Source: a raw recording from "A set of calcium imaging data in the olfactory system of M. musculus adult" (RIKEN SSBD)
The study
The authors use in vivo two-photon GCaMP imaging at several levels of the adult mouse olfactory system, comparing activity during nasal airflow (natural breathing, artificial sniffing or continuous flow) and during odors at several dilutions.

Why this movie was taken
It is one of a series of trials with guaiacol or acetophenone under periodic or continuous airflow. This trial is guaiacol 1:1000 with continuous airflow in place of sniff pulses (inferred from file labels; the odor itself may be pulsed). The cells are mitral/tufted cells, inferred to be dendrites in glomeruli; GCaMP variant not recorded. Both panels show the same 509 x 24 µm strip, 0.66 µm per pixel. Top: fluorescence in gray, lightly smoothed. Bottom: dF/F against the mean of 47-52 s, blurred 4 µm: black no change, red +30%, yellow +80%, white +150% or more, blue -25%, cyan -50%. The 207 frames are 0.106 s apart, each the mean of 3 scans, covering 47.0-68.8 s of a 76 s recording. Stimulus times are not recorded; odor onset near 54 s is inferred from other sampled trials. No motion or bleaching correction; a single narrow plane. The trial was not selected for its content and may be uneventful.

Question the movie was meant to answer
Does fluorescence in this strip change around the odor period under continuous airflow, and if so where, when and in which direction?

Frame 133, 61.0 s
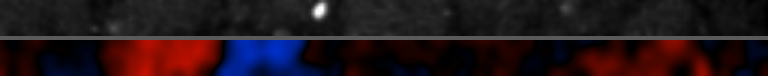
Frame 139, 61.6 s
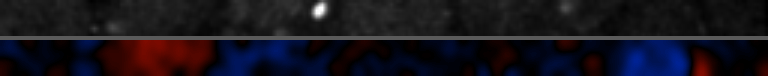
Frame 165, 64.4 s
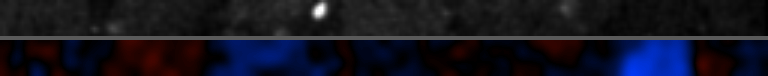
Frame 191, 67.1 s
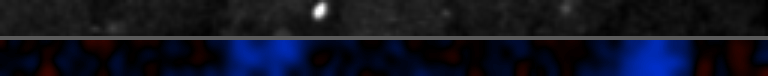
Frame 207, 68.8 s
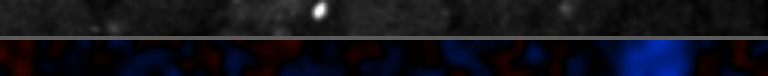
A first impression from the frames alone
Slow undershoot, over 7 s long, confined to the most strongly driven glomerulus. Seen: the core passes below baseline about 0.8 s after its last burst peak, keeps deepening to 16-18% low by 62-64 s and is still about 12% low at 68.8 s. The weaker responder never undershoots. The border on the outer side is sharp. Inference: a process that deepens over more than a second after firing ends is slower than an ordinary spike afterhyperpolarisation. Lingering GABA-B inhibition of sensory axons, depressed release, pump-driven hyperpolarisation or below-rest calcium extrusion are candidates. A further possibility is that steady airflow was tonically driving this glomerulus during the baseline, and the odor train desensitised the same sensory neurons to pressure, removing that drive. A hidden falling baseline during the train could also distort burst amplitudes and contribute to the lag.

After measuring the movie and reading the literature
After odor, a strongly driven glomerulus goes quiet
In all three guaiacol trials opened, from one imaging strip, the most strongly excited glomerulus fell well below its resting calcium level after the odor and stayed low for over seven seconds; in the single trial with artificial sniffs its response to the airflow pulses also shrank for several seconds, for reasons not tested.

First, what is missing: no trial without airflow or without odor was available, sensory axons were not imaged, and periodic guaiacol is one trial. The cause is therefore untested, and everything comes from one field.

The dip itself is real. In 3 of 3 guaiacol trials the most strongly driven glomerulus falls below its pre-odor level: in the main movie 0.8 s after its last burst, to -17% at 62-64 s and still -13% at the end. It is 44 µm wide with a sharp edge. Tissue pattern and position are stable. Averaging three scans or blurring by 4 µm cannot create it, though the excerpt hides its recovery.

The first reader's description needs amending. A patch at 240-300 px is also slightly low, and a narrow band outside the border is high. The weaker responder stays above or near baseline in the two continuous trials but undershoots in periodic 39. The percentages include a detector offset; the core reaches -25 to -27% after acetophenone, so the guaiacol dip is a large part of the signal that can be lost (inference).

Periodic trial 39 adds a probe: the air pulses. After guaiacol, the core's sniff response falls to 0.18 of normal and regains 0.67; the weaker responder settles at 0.36-0.40. Regions at 350-440 and 460-560 px keep 1.05 or more, so the air still arrived. A full-size sniff injected into the decay of the continuous trial is recovered at 0.98-1.03, so the burst tail does not hide it. Supralinear indicator response could exaggerate the loss.

The same measurement limits the claim. A flank region driven 2.5-fold keeps its response, and undriven 240-300 px falls, noisily. In acetophenone, core and weak responder nearly lose their sniff response, but two other strongly driven glomeruli respond 3.4-5.2 times more, with shifted phase, perhaps to residual odor. So loss of airflow response is not a general consequence of being driven.

Reduced sensory drive is the favoured reading (about 0.5), with lingering inhibition the main rival (0.3). An intrinsic afterhyperpolarisation is less likely: in periodic flow the weak responder loses more after the smaller burst, though across different odors. The argument from slow deepening is weak, since decay onto a lowered floor fits.

Post-odor suppression of mouse glomeruli is published (PMC13066794), and suppressed calcium usually accompanies reduced glutamate (PMC8059884). This is a new case of a known kind; only the reduced airflow response may be new, and the likely source paper could not be read.

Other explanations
1. Tonic airflow drive lost by desensitisation (the first reader's further possibility; a subset of reduced drive), about 0.25. For: core's sniff response falls with its resting level in 39; in continuous flow the core baseline (12.6-13.6) exceeds its periodic trough (10.3) while the weak one's (11.2-11.7) does not exceed its own (12.8). Against: the core's trough also falls below its pre-odor level in 39, the weak responder loses sniff amplitude as well, and spontaneous drive could supply the baseline. The deciding test, switching airflow off, does not exist in the movies available.
2. Lingering inhibition (GABA-B on sensory axons, periglomerular or granule), about 0.3. For: seconds-long, local; edge band stays high after odor. Against: nothing direct; dendritic imaging cannot separate it.
3. Intrinsic afterhyperpolarisation, pump current or calcium extrusion, about 0.12. Against: like for like in periodic flow, the weak responder peaks at +34% in acetophenone (36) and +55% in guaiacol (39), yet loses more after acetophenone (0.02-0.08 left against 0.36-0.48). Caveat: different odors, one trial each. My earlier comparison with a continuous-flow trial (+135%) was not like for like and is withdrawn.
4. Indicator nonlinearity: a supralinear GCaMP reports smaller sniffs from a lower calcium floor, exaggerating the amplitude loss. Not testable here. It would not explain the low resting level.
5. Residual odor mixing with or shifting sniff responses. Likely in acetophenone, where phases shift by up to half a cycle; in guaiacol 39 phases shift by 0.07 cycle at most in core and 0.02 in weak.
6. Focus, drift, bleaching, under 0.05: stable tissue, opposite change at the edge, amplitude loss beyond dimming.
7. Airflow failure, under 0.05: two undriven regions keep full amplitude.

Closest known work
PMC13066794 (opened), the nearest: mouse mitral/tufted dendrites imaged by two-photon, glomerulus by glomerulus; post-odor activity is anticorrelated with the odor response and outlasts it, and the discussion names suppression of glomeruli after odor offset. Same: compartment, direction, seconds-long duration. Different: 5 s odors (acetophenone among them, not guaiacol), population analysis, and no airflow-locked response measured during suppression in the passages read. Left as new: only the reduced airflow response during the dip, seen in one guaiacol trial.
PMC8059884 (opened): suppressed mitral/tufted calcium usually accompanies reduced glutamate input; mainly the odor period.
PMC13116878 (opened): glomerulus-specific basal activity, partly from spontaneous and airflow-evoked sensory firing; supplies a baseline that could be lost.
PMC4585128 (keyword read only; abstract): weaker odor responses after a 30 s odor, from reduced peripheral input; habituation to odor, not airflow.
PMC5719977 (opened): mitral cells adapt to odor backgrounds; attributes the early phase to sensory neurons.
PMC6597857, PMC3610170, PMC11908152: opened; no matching undershoot in the passages read.

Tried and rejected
Lateral shift as the cause of the dark core and bright edge: rejected in the main movie, at most about 0.1 µm. Burst tail as the cause of lost sniff amplitude: rejected by the injection control. Global dimming: rejected. Reduced shared fluctuation in the core (0.80 to 0.43 in 38, 0.91 to 0.45 in 37) as proof of silencing: indecisive, since it halves with the display mean. True dF/F from the implied offset (about 22 display units): not used, display black need not be detector zero. Block SDs in a check: not used, the last block includes odor onset. Recovery constants: not relied on.

Raw-data handling: frames average 3 scans (0.106 s), which samples a 0.6 s sniff about 5.7 times and cannot make a seconds-long dip; the 4 µm blur affects edges, not a 44 µm core; the 47-52 s baseline is flat enough that its choice does not make the dip; the excerpt does hide recovery, and a single plane hides depth.

Corrected from my first version: 'driven glomeruli become deaf while neighbours keep theirs' was too broad, as was 'untouched neighbours' for the increasing acetophenone glomeruli, which were strongly driven.

